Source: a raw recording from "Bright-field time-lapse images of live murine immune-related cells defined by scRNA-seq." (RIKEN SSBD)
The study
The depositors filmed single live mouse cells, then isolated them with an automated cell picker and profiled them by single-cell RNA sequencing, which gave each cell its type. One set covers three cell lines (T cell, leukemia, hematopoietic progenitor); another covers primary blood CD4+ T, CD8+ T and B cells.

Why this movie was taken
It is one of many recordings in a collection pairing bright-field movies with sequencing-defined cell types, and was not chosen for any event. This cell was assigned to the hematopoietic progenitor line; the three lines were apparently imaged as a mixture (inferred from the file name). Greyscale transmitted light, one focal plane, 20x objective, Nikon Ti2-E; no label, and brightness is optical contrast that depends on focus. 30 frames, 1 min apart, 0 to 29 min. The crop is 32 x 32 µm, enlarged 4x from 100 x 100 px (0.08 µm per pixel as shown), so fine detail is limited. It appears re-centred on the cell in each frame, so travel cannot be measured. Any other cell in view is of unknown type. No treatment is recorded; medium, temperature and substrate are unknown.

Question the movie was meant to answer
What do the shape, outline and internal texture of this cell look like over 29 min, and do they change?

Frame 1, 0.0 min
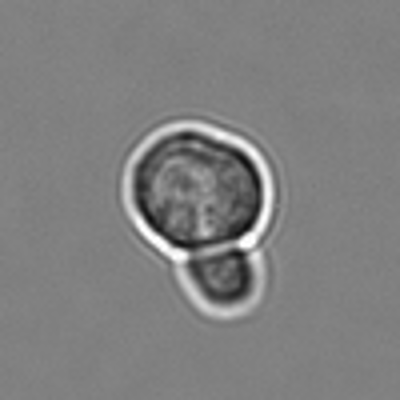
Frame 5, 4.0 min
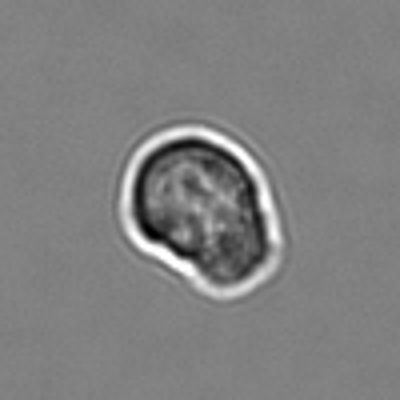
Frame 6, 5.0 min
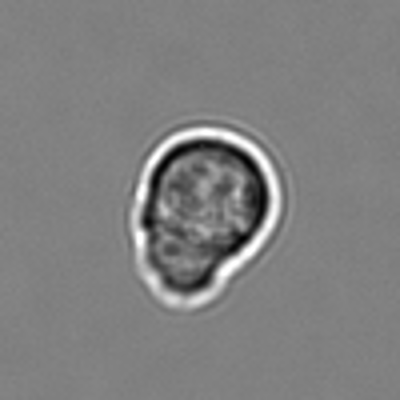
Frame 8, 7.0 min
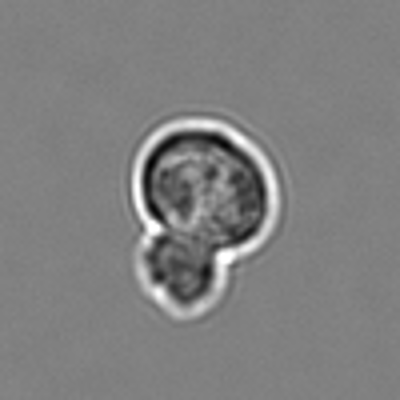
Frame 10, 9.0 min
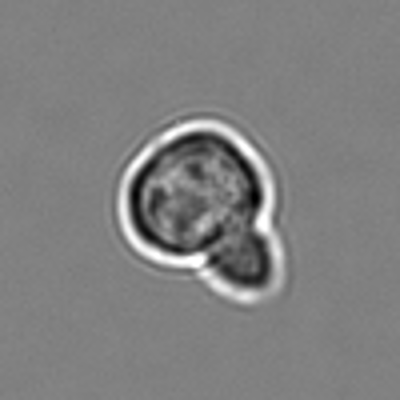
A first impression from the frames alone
A wall-like boundary across the neck repeatedly forms and disappears while the lobe never separates. Seen: a line runs across the neck, nearly from notch to notch, at 0, 11 and 17 min, and a dark edge does so at 28 min. At 4, 15-16 and 18 min no complete wall is visible, and granular texture appears to run through the junction. The lobe is attached in every frame. Established: a bleb can re-form cortex beneath its membrane while the old layer is dismantled, but simple blebs are usually shorter-lived than this lobe. Inference: the neck may carry a cortical ring or sheet that assembles and disassembles reversibly, a partial septation that never commits to abscission. A small attached cell or fragment whose contact plane tilts in and out of view would look similar, and one focal plane cannot separate the two.

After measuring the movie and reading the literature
Flickering neck line on a knob-bearing blood cell
In one blood progenitor cell that kept a small knob for half an hour, a line across the base of the knob was clear in 13 of 30 frames and came and went; the more likely reason is a changing view of the rounded cell body, not a wall that is built and removed, but no test that could settle this was possible.

The tests that would settle the cause, a z-stack and labels for membrane, cortex and nucleus, cannot be run on this record. What follows is one cell in one focal plane.

The cell is a round body about 10 um across with a small knob attached in 30 of 30 frames. The first reader saw a line across the knob's base that comes and goes. That is there: ridges traced from notch to notch exceed random chords in the same body in 13 of 30 frames, 8 look like ordinary texture and 9 are intermediate. Frames 1, 12, 18 and 28 are clear positives; 5-8, 16 and 19-20 are open.

The proposed meaning, a cortical wall built and dismantled, is untested and not supported over simpler accounts. Two touching T cells give a strong line in 28 of 30 frames, the other two being chord errors. Here a bright line that strong occurs in 2 of 30, and the knob merges smoothly with the body at frames 5-7. This favours one continuous cell. Against that, frames 1 and 18 look like crisp interfaces, frame 1 falls in the control's range, and the control is not a small tilted fragment; a separate body stays at about 20%.

A leukemia cell with ruffles at one end and a knob at the other shows something similar in 6 of 22 measurable frames, judged against the main movie's null. At its frame 23 an arc bounds an inner rounded region although the outline has no neck, so an arc does not need a neck wall. In our cell the dark line often appears to continue the body's rim in polar view (by eye). Line frames have a slightly smaller outline (p = 0.04) and rounder body (p = 0.06; p = 0.042 on a median split), uncorrected, with exceptions both ways. Neck width, protrusion length and global focus do not predict the line, which also counts against a simple groove or tilt model. No significant persistence between minutes was found; a cycle faster than 1 min is not excluded.

Could the recording make it? Bicubic enlargement and re-centring would not draw a line that beats the within-cell null. A single focal plane could make a permanent boundary seem to vanish, or a groove look like a wall; 1-min sampling hides anything faster.

My reading, about 65% and inferred: a uropod-like or stable knob whose junction changes in sharpness and tilt as the cell moves. Nearest opened papers: uropods in CLL cells and blood progenitors (PMC7010256) and myosin-rich leader bleb necks in melanoma (PMC8253594). What is left as new is only the intermittent bright-field line, in one progenitor-line cell; the record does not mention it, and the three other progenitor movies have no lasting lobe to test.

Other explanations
1. Separate small cell or fragment stuck to the cell, tilting in and out of view (about 20%). For: crisp interface at frames 1 and 18; knob out of focus at 22 and 28; bright value >= 20 in 2 of 30 frames, overlapping the control. Against: control pair >= 20 in 28 of 30 frames (median 34) versus median 10.8 here; smooth merging at frames 5-7. But the control is one pair of equal-sized T cells lying side by side; a small tilted fragment was not available as a control.
2. Cortical ring or sheet forming and dissolving at the neck, a reversible partial septation (about 10%). For: myosin and cofilin-1 concentrate at leader bleb necks in melanoma cells (PMC8253594); the line does come and go. Against: no marker; similar appearance in a leukemia cell (which could itself have such a ring); no significant minute-to-minute persistence, though a cycle faster than 1 min is not excluded.
3. Stalled or reversing division, or apoptotic fragmentation (about 4%). Against: lobe about a fifth of the outline, stable area for 29 min, no second nucleus seen.
4. Noise or processing only (about 1%): exceeds the within-cell null; no link to global focus.

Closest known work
Nearest, PMC7010256 (opened at passages): CLL cells, and by its own account human hematopoietic stem/progenitor cells, adopt a polarized form with leading edge and uropod. Same: knob-bearing blood cell shape (if this knob is a uropod). Differs: no on-off neck line in the passages read.
PMC8253594 (opened at passages): myosin and cofilin-1 at the leader bleb neck in confined melanoma cells; blebs with long necks that do not retract after loss of cofilin-1 and ADF. Nearest precedent for a neck structure; differs in confinement and cell type.
PMC2794375 (opened at passages): flotillins in uropods of lymphoid, myeloid and primitive hematopoietic cells; stained molecules.
PMC9337749 (opened at passages): review; blebs grow in tens of seconds, cortex reforms, some cells keep stable blebs.
PMC4328143 (not opened; abstract in search): stable-bleb migration of zebrafish progenitors.
Left as new: only the description of an intermittent bright-field line at the base of a lasting knob, in one progenitor-line cell, with something similar in one leukemia cell. Not found in 10 searches.

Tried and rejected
Opening-based body/lobe split: failed at frame 16 and cut the lobe wrongly; replaced by a dividing chord. Neck width, lobe area, protrusion length, knob bulge, neck offset and global focus as predictors of the line: none significant. Slow assembly/disassembly cycle: no significant lag-1 autocorrelation. Automatic chords in the leukemia movie were misplaced or unusable in frames 2, 10, 11, 12, 14, 16, 20, 22-24, 26 and 30; 14, 20, 23 and 26 were re-measured by hand, with 21 and 28 as checks. There, frame 26 is intermediate (dark 9.3), not clearly open, and frame 14 also (9.2). Low T cell values at frames 11 and 30 were chord errors. Not done: measuring rim continuity, a null for the leukemia movie, local focus of the knob.

